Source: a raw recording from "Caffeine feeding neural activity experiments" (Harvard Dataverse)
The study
Five starved, tethered adult female Drosophila were imaged in 4-min trials before, during and after drinking sucrose alone (one fly) or sucrose with 8 mg/ml (one fly) or 40 mg/ml caffeine (three flies), to compare neural activity and behaviour. Trials of one fly are repeated measures.

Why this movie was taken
It is a post-feeding trial of the sucrose-only control fly (starved 21-23 h, fed 8 mg/ml sucrose), starting 19.4 min after the feeding trial began. All neurons express GCaMP6f (calcium) and tdTomato (anatomy). The two-photon view is a cross-section of the cervical connective, axons linking brain and nerve cord; dorsal is up (inferred), with the paired giant fibres at the dorsal midline. Top left: GCaMP green, tdTomato magenta, not motion-corrected. Top right: motion-corrected GCaMP dF/F (black 0 or less, blue 40%, red 100%, orange 200%, yellow 300%, white 400% or more); F0 comes from this trial's dim frames, and residual motion can mimic signal, mainly at edges. Bottom: synchronised side camera, head right, fly on an air-supported ball. 243 frames, 0.986 s each, 0-239.5 s; time-averaging blurs moving legs and ball. 0.48 µm/px across; side view scale unknown.

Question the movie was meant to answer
After sucrose without caffeine, does activity in the connective change during the trial, where, and how does it relate to the fly's movement?

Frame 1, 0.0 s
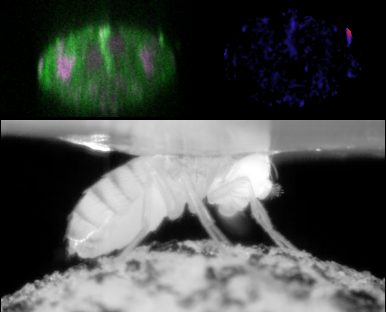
The cervical connective carries the traffic between the fly's brain and nerve cord: descending axons deliver commands for walking, grooming and posture, while ascending axons report what the body is doing. Spikes let calcium into these axons and brighten GCaMP6f, whereas tdTomato marks anatomy whether or not they fire. Because all neurons express both, each patch pools many thin axons; the two dim, rounded profiles flanking the dorsal midline are probably the large giant fibres of the escape pathway. Calcium and indicator decay smooth fast spiking, so the recording reports slow population activity rather than individual steps.

This fly has drunk sucrose without caffeine, so the trial asks whether the fed state alone is accompanied by changing axonal activity, or whether activity simply follows movement.

At the start the fly is standing quietly: its legs are planted and sharply resolved, and the ball's texture is unsmeared, so little moved during this exposure. The soft haze beneath the mouthparts could be a moving proboscis or an out-of-focus leg. The connective is correspondingly near baseline, with sparse dF/F mostly below 40% and a faint dorsal midline streak. The one stronger patch sits at one dorsolateral edge; GCaMP there stands about 60% above its quiet level while tdTomato is unchanged, so a few axons active at rest explain it better than tissue shift.

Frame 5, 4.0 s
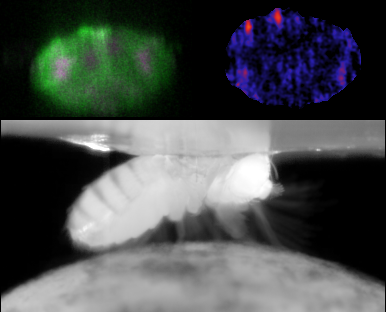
The fly has gone from standing to brief bouts of walking, and axon activity in the connective rises with them. Legs and ball are partly smeared at 1 s and fully so at 2 s. At 3 s the ball stops and the middle and hind legs are planted while the forelegs keep sweeping ahead of the head; by 4 s the whole body is moving again. A mouthpart-like structure extends below the head at 1 and 4 s, making a moving proboscis likelier for the earlier haze.

Weak dF/F spreads across the connective at 2 s, eases at 3 s and returns at 4 s, with paired lateral patches following the same pattern. This probably combines descending drive and ascending leg feedback, which one-second sampling cannot separate. The dorsal axons behave differently: one dorsolateral focus and one focus near the midline are brightest at 3 s, when only the forelegs move, so they may relate to foreleg or proboscis actions. GCaMP at the dorsolateral focus doubles while tdTomato stays level, so this is calcium rather than a shift of the tissue edge.

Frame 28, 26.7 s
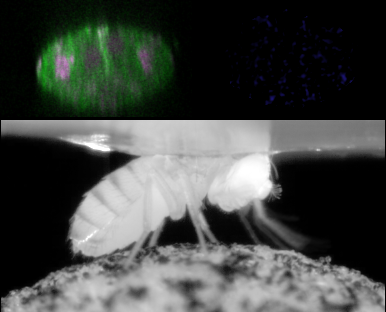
Connective activity rises and falls with movement, then subsides to near baseline as the fly settles. During stepping at 8.9-10.9 s the dorsolateral, lateral and ventrolateral axons are active together; at 13.9 s, with the visible legs planted and the proboscis lowered, all of them fade. By 26.7 s, after further movement, almost no dF/F remains, so the sucrose-fed state alone does not hold this population active.

The dorsal axons now separate into groups. From 15.8 to 17.8 s the forelegs lift and sweep high before the head, probably reaching or grooming, while the middle and hind legs stay planted. One inner dorsolateral focus, silent at 13.9 s, rises above 100% while the axons nearer the midline stay weak. At 19.8 s, just after a stepping bout, the pattern reverses: two foci beside the dorsal midline flare to roughly 200-240% while most other axons are quiet, and they fall by about half a second later. GCaMP there nearly triples while tdTomato rises by less than a fifth, so this is a calcium event. A lowered mouthpart at 22.8 s and low foreleg sweeping at 26.7 s recruit neither group strongly, so any foreleg link concerns the high, lifted action.

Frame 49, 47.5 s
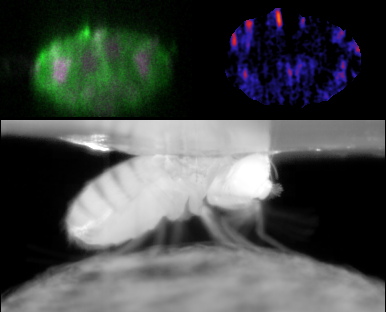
The resting fly keeps its connective quiet, breaks the rest with one short burst, and later resumes sustained stepping that recruits axons across the cross-section. From 26.7 to 34.6 s dF/F stays near baseline while the forelegs move low, and a rounded mouthpart is lowered at 29.7 and 33.6 s without dorsal foci, weakening a proboscis link.

At 35.6 s legs and ball blur, and one midline-adjacent focus rises to about 150% while the dorsolateral axons stay weak. It is still about 125% at 36.6 s as the ball slows, and has gone by 37.6 s, when the hind and middle legs hold new positions. GCaMP at this spot more than doubles with only a small tdTomato change, so these axons really fire without the dorsolateral group.

After quiet until 42.6 s, legs and ball blur at 43.5 s and dF/F rises only weakly. One second later the dorsolateral axons reach about 200% and ventrolateral axons on both sides join; by 47.5 s, with the abdomen lifted, the midline-adjacent focus leads at about 165%. The one-second delay fits calcium accumulation and indicator rise. The putative giant fibres stay dim, consistent with ordinary locomotion rather than escape.

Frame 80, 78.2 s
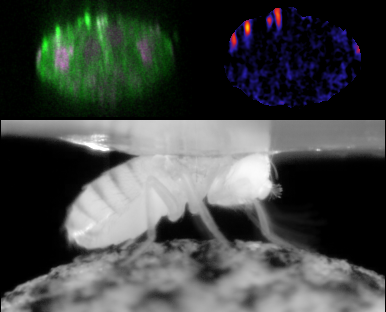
The fed fly alternates walking bouts with rest, and the broad axon population tracks those bouts. A midline-adjacent focus left at 48.5 s fades within a second, and at 52.5 s the ball is still and dF/F has nearly vanished. Stepping from 55.4 s recruits dorsal, lateral and ventral axons until about 61 s; activity is almost gone at 63.3 s, returns in a short bout at 65.3-66.3 s, when the inner dorsolateral focus reaches about 300%, and has gone again by 68.3 s. These falls within two or three seconds show that calcium from a bout clears quickly but can still colour the first second or two of a pause. The lowered mouthpart at 52.5 and 68.3 s again brings no dorsal activity.

The dorsal axons then act more selectively. At 73.2-74.2 s the forelegs sweep high before the head and the ball moves modestly; the inner dorsolateral focus is strong while the outer dorsolateral and midline-adjacent axons stay weak. tdTomato at that focus dims slightly at 73.2 s as GCaMP rises, which favours real calcium, probably related to posture or foreleg action. Full stepping at 75.2-77.2 s then brings in all dorsal groups. Their foci at 78.2 s, when the ball is almost still, come one second after that bout and may be largely decaying calcium. The putative giant fibres remain dim.

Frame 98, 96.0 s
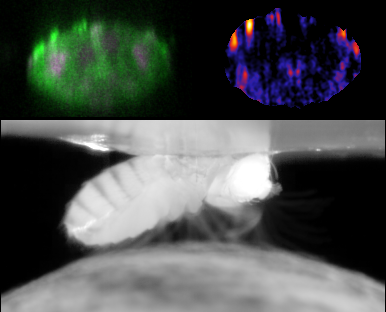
The fly moves in a string of bouts, and its axon groups build up and clear at different times. When stepping resumes at 81.2 s the dorsal axons lead, and at 82.1-86.1 s the inner dorsolateral focus reaches 400% or more, the outer edge on the same side up to about 300%, and lateral axons on the other side join, with ventrolateral activity near 100%. From 86.1 to 89.1 s, while the legs still move, the inner focus falls steadily but the outer and midline-adjacent axons stay strong, so these groups are at least partly independent.

As the ball slows at 90.1 s the outer dorsolateral and midline-adjacent foci are still bright; the outer focus then roughly halves each second, as decaying calcium would. By 93.0 s the legs are planted and the proboscis is lowered, and nearly all activity, foci included, has vanished. Faint sweeps ahead of the head persist, so if these are a foreleg, its motion alone does not drive the foci.

Stepping from 94.0 s brings everything back, and by 96.0 s both dorsolateral and lateral sides and a symmetrical pair in the central-ventral connective are active. That pair lies away from the edge, so tissue shift is a poor explanation. The putative giant fibres stay dim.

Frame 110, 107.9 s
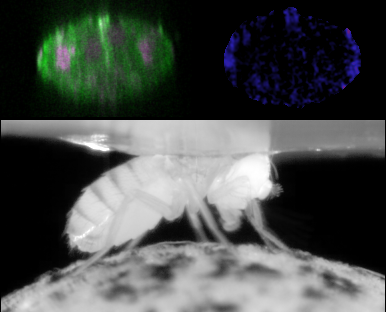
The fly runs through a further series of walking and leg-movement bouts before settling, and its axon activity follows the type of movement rather than ball speed alone. Broad activity is strong at 98.0, 103.9 and 105.9 s, when the forelegs sweep high before the head. At 101.9 s the ball is most smeared, yet activity is weaker, with the proboscis lowered; one second later the abdomen swings briefly downward. The movement at 101.9 s is therefore probably not the same stepping pattern.

The dorsolateral foci remain at 100.0 s, when the ball is still, but they lose about half their strength by 100.9 s, before vigorous movement resumes. With the forelegs low at this pause, decaying calcium from the preceding bout is the simplest explanation.

Dorsolateral activity is clearly bilateral in this series. At 105.9 s discrete ventral foci on both sides join in, away from the edge and so probably real calcium signals, perhaps leg-related. By 107.9 s the legs are planted, the proboscis is lowered and nearly all activity has gone. The putative giant fibres stay dim.

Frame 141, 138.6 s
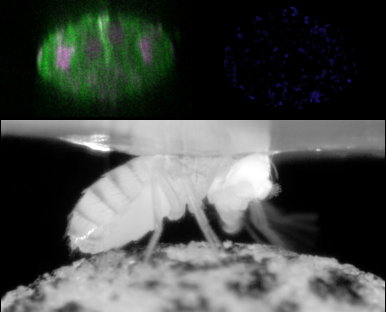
The connective switches between active and near-silent states again, and its dorsal axons do not all fire together. During vigorous stepping at 109.9-113.8 s the dorsolateral groups on both sides and the ventrolateral axons are strongly active, and the focus on the side that was weaker before now reaches 400% or more at 110.8 s. The midline-adjacent focus is comparatively weak at 112.8 s; at 133.6 s, in slower movement, it is strong and the dorsolateral pair has faded, which suggests separate axon groups.

At 130.6-131.6 s the fly raises its forelegs and sweeps them high before the head while its other visible legs stay planted. The inner dorsolateral focus reaches 400% or more at 131.6 s, with the outer edge and midline-adjacent axons weak. The connective shifts strongly here, but tdTomato at that focus dims while GCaMP doubles, so the calcium rise is real. This supports a link to raised-foreleg action or its posture.

Low foreleg sweeping accompanies bright foci at 122.7 s, one second after stepping, but near silence at 138.6 s, so leftover calcium is the likelier source at 122.7 s. A lowered proboscis accompanies near silence at 117.8 and 138.6 s. At 116.8 and 118.8 s a small focus appears alone at the opposite dorsolateral edge while the fly stands. The return to near baseline argues against progressive build-up after sucrose.

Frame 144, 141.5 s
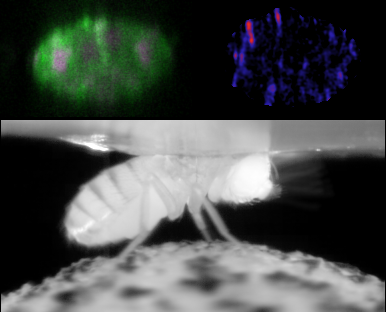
The fly leaves its resting state, and its axons join in sequence. At 139.5 s the proboscis is already partly retracted and the forelegs sweep more widely, yet only faint lateral and ventral dF/F appears. By 140.5 s the fly is probably stepping vigorously on the smeared ball. Weak activity spreads through the connective, and the midline-adjacent focus rises. At 141.5 s the ball has nearly stopped, the middle and hind legs hold a new stance, the proboscis is fully retracted and the forelegs sweep high before the head. Only then does one dorsolateral focus become strong, reaching about 100%.

Because that focus grows as stepping subsides, it is not simply decaying calcium from the bout, though indicator lag could delay its peak. It rises with the raised forelegs, as at 131.6 s, which favours high foreleg action or the posture that goes with it. The connective shifts in this posture, but tdTomato at the focus does not rise with it, so edge motion alone is an unlikely cause. The putative giant fibres remain dim.

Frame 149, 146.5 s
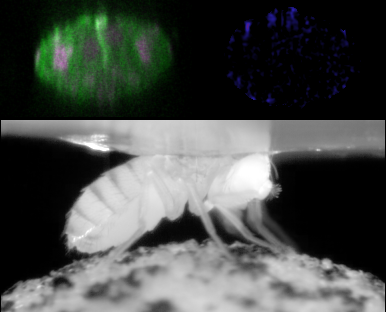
The fly keeps moving for about three more seconds, then lowers its forelegs and settles, and connective activity collapses with that change of posture. Through 144.5 s the forelegs sweep high before the head and the dorsolateral focus persists, strongest at 142.5 s. The lateral axons on the opposite side instead rise when the ball smears at 142.5 and 144.5 s and fade in the slower moment between. The first group therefore follows the raised-foreleg state and the second follows stepping vigour, although the lateral focus hugs the edge and switches fast enough for tissue motion to contribute.

By 145.5 s a foreleg reaches down toward the ball, the ball is sharper and activity has largely faded. At 146.5 s dF/F is nearly gone while a lowered foreleg still moves modestly. This supports high foreleg action or active posture over foreleg motion in general. The foreleg shin now hangs beneath the head, so some "lowered proboscis" sightings I reported may have been foreleg.

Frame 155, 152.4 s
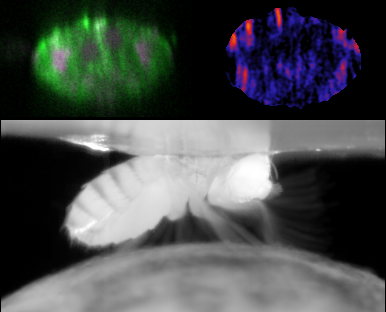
The fly starts another walking bout, and its axons again join in sequence. At 147.5 s the legs are planted and the connective is near silent; a rounded proboscis hangs below the head, distinct from the foreleg, so at least some lowered-proboscis sightings at rest were real. Vigorous stepping smears legs and ball at 148.5 s, yet only faint, mainly lateral dF/F appears. One dorsolateral group and the midline-adjacent axons brighten sharply at 149.4 s, once the forelegs sweep high.

While the ball keeps moving, the midline-adjacent focus fades from 149.4 to 151.4 s and returns at 152.4 s. It is already falling at 150.4 s, while the forelegs still sweep high, so it does not simply follow foreleg height. The dorsolateral focus persists throughout, suggesting a longer-lasting signal or slower calcium decay. Tissue blur at 151.4 s may exaggerate the dip.

By 152.4 s both lateral sides and central-ventral axons are recruited, probably by continued vigorous movement and calcium accumulation. The putative giant fibres stay dim.

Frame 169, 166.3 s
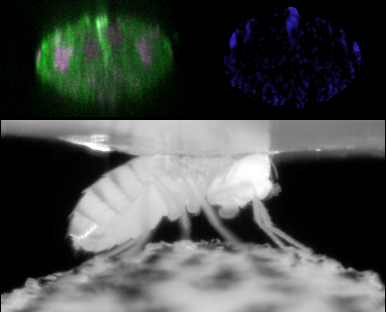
The fly pauses stepping with its forelegs raised, resumes stepping and then settles, and its dorsal axon groups behave differently in each state. From 154.4 to 156.4 s the ball slows and the forelegs sweep high before the head. The inner dorsolateral focus stays at or above 100%, while the outer dorsolateral edge falls to about 25% and the midline-adjacent focus fades. When the forelegs drop toward the ball at 157.4 s, the inner focus weakens too. Because its neighbours lose their calcium within a second or so, decay alone does not easily explain its persistence; this again links it to raised-foreleg action or the accompanying posture. It rebounds at 159.3 s as the ball smears, with less extensive foreleg sweeping, so stepping engages it as well.

Continued movement at 161.3-164.3 s brings in both lateral sides and the ventrolateral axons. By 166.3 s the legs are planted and the proboscis is lowered, and nearly all activity is gone. A weak dorsal-midline patch remains, resembling the faint streak at the first rest; it may be rest-related activity or a positional shift.

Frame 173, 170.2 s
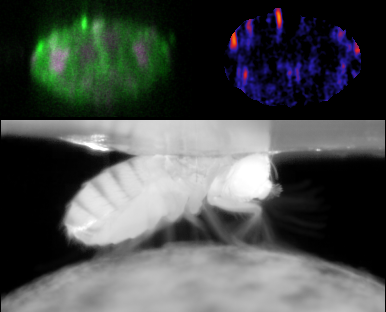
The fly rests for two more seconds, then breaks abruptly into vigorous leg movement, and its axons again brighten after movement starts. While the legs stay planted, the proboscis extends further below the head by 168.2 s, yet connective activity falls to its lowest, so extension itself recruits little of this population. By 169.2 s the proboscis is retracted, legs and ball are smeared and the forelegs sweep before the head, but only weak dF/F with small dorsolateral foci appears. A second later the midline-adjacent axons reach roughly 200%, joined by both dorsolateral edges, ventrolateral axons and a central-ventral pair. This lag probably combines calcium accumulation with indicator rise time.

The midline patch at rest faded over two seconds and sits beside the axons that now brighten, so they are separate structures. In raw GCaMP the active one is a compact profile next to the broader midline streak, favouring real calcium, although the connective also shifted. The putative giant fibres stay dim.

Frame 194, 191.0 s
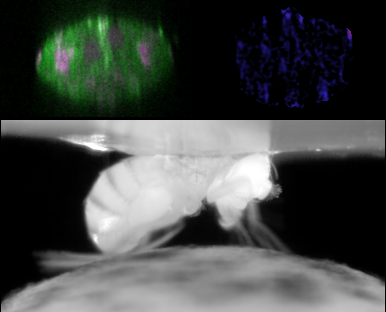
The fly switches from walking-like bouts to a different movement that barely recruits the connective. Through 177.2 s vigorous stepping keeps both dorsolateral groups active while the midline-adjacent axons wax and wane. With legs planted at 180.1 s activity collapses, and renewed stepping by 183.1-184.1 s brings the dorsal, lateral and ventrolateral axons back strongly.

The hind legs begin to sweep behind the fly at 187.0 s, when the dorsolateral axons are still bright from stepping. By 188.0 s the abdomen curls down toward the ball and those axons have gone quiet; the movement continues at 191.0 s. Legs and ball are smeared, yet dF/F is near baseline, with only weak midline and paired ventral signal. The corrected field loses some lateral edge here, but raw GCaMP also lacks the bright dorsolateral profiles. The hind legs are perhaps grooming the abdomen or pushing the ball, probably with much of the control inside the nerve cord.

So broad activity tracks particular motor states, not movement in general as I suggested. The proboscis is lowered throughout this movement, so it does not simply mark rest.

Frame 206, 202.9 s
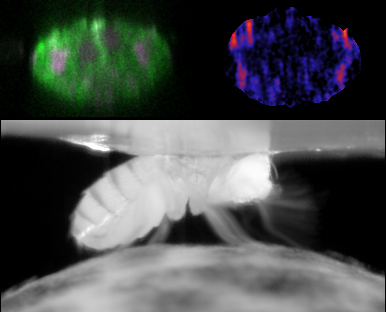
The fly ends its hind-leg behaviour and switches back to the raised-foreleg, walking-like state, and the dorsal axon groups hand over as it does so. From 193.0 to 198.9 s the abdomen stays curled and the hind legs sweep behind it, while the midline-adjacent axons brighten almost alone, near 100%. GCaMP at their compact profile more than doubles for a tdTomato rise of about a quarter to a third, and the connective holds its shape, which favours real calcium. They stay bright at 195.0 s, when the ball slows. They were quiet at 191.0 s in much the same posture and grew over the next three seconds, so abdominal bending alone does not explain them. I said this behaviour barely recruits the connective; it can recruit this group selectively.

Foreleg sweeping begins around 198.9 s, and the midline-adjacent focus climbs to its peak, about 200%, at 199.9-200.9 s, while the abdomen is still curled and then swings up. At 200.9 s weak activity spreads and dorsolateral foci join. By 202.9 s the abdomen has uncurled and the forelegs sweep high; both dorsolateral and lateral groups are active while the midline-adjacent focus has vanished. This probably reflects separate motor-state signals that overlap briefly at the transition.

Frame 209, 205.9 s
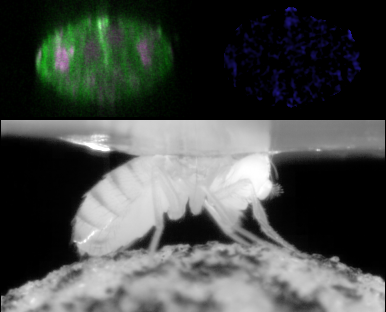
The fly ends its stepping bout and plants its legs, and the connective returns to near baseline within about two seconds. At 203.9 s the legs and ball still blur and the forelegs sweep before the head. Both dorsolateral groups and the ventrolateral axons stay active, although one dorsolateral group is already weakening.

By 204.9 s the ball is still and only a faint foreleg sweep remains. The ventrolateral foci have dropped to weak signal, while the other dorsolateral group keeps a small focus that is gone by 205.9 s. This group may receive drive that briefly outlasts stepping, but it also started brighter, so ordinary calcium decay could explain the order. The rapid fall suggests that foci lasting several seconds in earlier pauses needed continued firing.

The midline-adjacent axons do not rebound on stopping; only the weak midline patch seen in earlier rests persists. A return to near baseline this late again argues against sustained build-up after sucrose.

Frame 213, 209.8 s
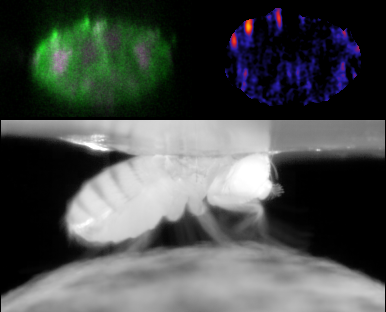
The fly rests for two more seconds, then launches another walking-like bout, and this time its dorsal axons brighten within the first second of movement. At rest the proboscis lowers again by 207.8 s while the connective falls to its quietest, with only thin lateral-edge signal; a faint foreleg sweep at that moment recruits nothing more.

At 208.8 s the legs and ball blur, the forelegs sweep high and the proboscis retracts. One dorsolateral group is already above 100%, joined by midline-adjacent axons and a small opposite focus. The roughly one-second lag in earlier bouts is therefore not fixed; it probably depends on when movement begins within an exposure and on how strongly each group is driven.

By 209.8 s the abdomen has lifted and the foreleg sweep is lower, yet the foci strengthen and weak ventrolateral activity spreads, so stepping drives these axons without high foreleg sweeping. The dorsolateral and midline-adjacent groups now rise together, so their earlier alternation is not obligatory. Their compact GCaMP profiles favour real calcium, although the connective shifts. The putative giant fibres stay dim.

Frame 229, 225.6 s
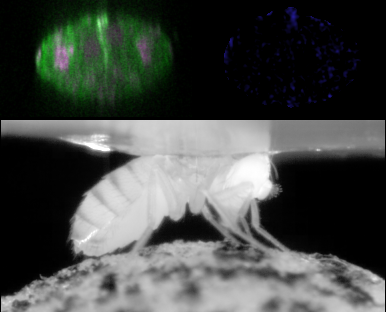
The fly ends one stepping bout, makes another after a pause with raised forelegs, pauses again and then rests with its forelegs down; its connective falls nearly silent. While stepping smears the ball at 212.8, 217.7 and 220.7 s, the dorsolateral axons stay strongly active. The midline-adjacent focus follows its own course: it fades by 213.8 s, is weak at 217.7 s, returns to about 125% at 218.7 s and is nearly gone again by 220.7 s, although stepping continues. By 220.7 s lateral and ventrolateral axons on both sides are active.

The pauses at 214.8 and 222.7 s resemble each other: the forelegs still sweep high, but broad activity has fallen and mainly the inner dorsolateral focus remains, weakened. The wider population therefore follows stepping vigour, while this focus again accompanies raised forelegs, with decaying calcium probably contributing. It is gone at 225.6 s, when the forelegs are planted too.

The midline patch reaches about 100% during stepping at 220.7 s. GCaMP there rises by more than half while tdTomato barely changes, so this is real activity and my "rest-related" reading of it was too narrow. The putative giant fibres stay dim.

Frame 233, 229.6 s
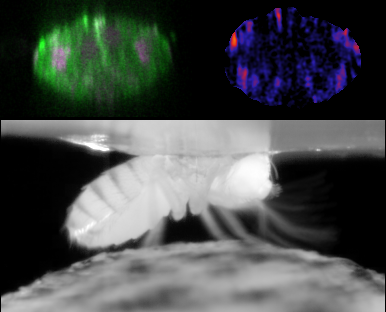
The fly starts another walking-like bout from rest, and its midline-adjacent axons join later than the lateral and ventral ones. At 226.6 s a faint foreleg sweep begins while the other visible legs, including the near foreleg, stay planted, and the connective remains near silent. Such slight single-foreleg motion does not recruit these axons, although a brief sweep late in the exposure could precede detectable calcium.

When legs and ball smear at 227.6 s, ventrolateral axons brighten on both sides together with the dorsolateral edges. The midline-adjacent axons become strong only at 228.6 s, as the ball blurs most and the outer dorsolateral focus on one side passes 100%. By 229.6 s the ball is slowing and the midline-adjacent focus is weakening, but the outer dorsolateral focus holds and a paired central-ventral signal sharpens. Its symmetry and distance from the edge favour real calcium, perhaps from leg-related ascending or descending axons. The putative giant fibres stay dim.

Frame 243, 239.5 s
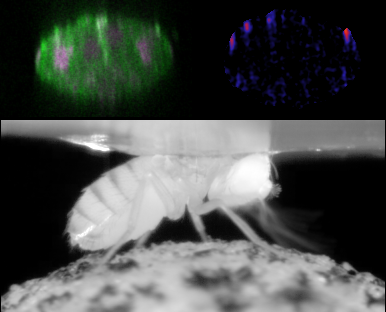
The fly stops once, rests and makes a last stepping bout, and one dorsolateral axon group is active while it rests. Vigorous stepping at 231.6 s recruits dorsal, lateral and ventral axons. When the legs plant at 232.6 s, the midline-adjacent and outer dorsolateral foci remain strongest, and both are gone by 234.6 s.

At that moment, with legs still and proboscis lowered, a focus on the opposite dorsolateral edge stands almost alone, above 100%, and holds there for about two seconds. It strengthens as the forelegs sweep at 236.5 s and the fly steps at 237.5 s, peaks near 280% at 238.5 s, when the ball has stopped, and weakens by 239.5 s. GCaMP at this spot more than doubles during the rest while tdTomato changes by no more than 5%, so real calcium is much likelier than a shift. The same edge was active at the first rest (0.0 s) and briefly in later ones, including 116.8 s, so it may carry a postural or preparatory signal. A lowered proboscis therefore does not guarantee dorsal silence.

Overall, activity changed with motor state without clear progressive build-up. One fly's trial cannot isolate sucrose's effect.

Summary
The cervical connective carries descending commands and ascending body signals, and GCaMP6f reports their pooled, slow calcium activity. The fly stood quietly at 0.0 s with sparse dF/F, then alternated leg-movement bouts with rests until 239.5 s. During vigorous stepping, dorsolateral, ventrolateral and often central-ventral axons brightened on both sides (96.0, 152.4 s). When the legs planted, activity usually collapsed within one to three seconds (107.9, 166.3, 205.9 s).

Axon groups were partly independent. Midline-adjacent axons flared almost alone at 19.8 and 35.6 s and during abdomen-curled hind-leg movement at 193.0-198.9 s, probably grooming or ball-pushing, yet were absent at 202.9 s. An inner dorsolateral focus on one side was active both in stepping and whenever the forelegs were raised high with little ball motion (15.8-17.8, 131.6, 155.4 s). A lowered proboscis predicted little. tdTomato changed much less than GCaMP at the main foci, so most of this is calcium rather than tissue motion. The putative giant fibres stayed near baseline, as expected without escape, although a brief spike could be missed.

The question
Partly answered. Activity changes repeatedly during the trial, mainly in dorsolateral, midline-adjacent and ventrolateral axons, with weaker central-ventral signal. Its broad part follows stepping: mean dF/F correlates with ball blur (r about 0.7) and averages about 4% at rest against 17% during stepping. The match is imperfect: activity can lag movement onset by about a second (169.2-170.2 s), persist in one group when stepping stops (155.4 s) or stay low despite movement (188.0-191.0 s). Resting level shows no upward trend from start to end, which argues against sustained build-up, although F0 from this trial's dim frames hides any steady offset. An earlier post-sucrose trial of this fly and an unfed trial of another fly show similar correlations, so coupling to movement is not peculiar to this trial. One-second sampling leaves cause and direction unresolved, and one fly cannot show sucrose's effect.

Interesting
1. Midline-adjacent axons can fire while dorsolateral axons are nearly quiet (19.8, 35.6, 193.0-198.9 s). They may carry a posture or action signal that stepping also engages. Moonwalker ascending neurons, which are active during ball pushing in other flies (PMC10076225), are one candidate, but nothing here identifies the axons. I am fairly sure of the dissociation, less of its meaning, since 191.0 s showed similar posture without it. Imaging sparse driver lines during scored behaviour, then silencing them, would test this.

2. The inner dorsolateral focus was above 60% in all 16 frames with raised forelegs and little ball motion, while its outer neighbour was weak. It could be a foreleg or head-grooming signal, or a posture signal; in other flies some ascending neurons are active in walking and several foreleg behaviours (PMC10076225). Confidence is moderate, because the connective shifts most in this posture and some pauses follow stepping closely. Leg tracking with faster imaging would test it.

3. A focus on the opposite dorsolateral edge appears at quiet stance (0.0, 116.8, 234.6-235.5 s). Flat tdTomato makes tissue shift unlikely; it could be a postural or preparatory signal. Confidence in real calcium is moderate to high, in its meaning low. Head and neck tracking with imaging at several depths would test this.

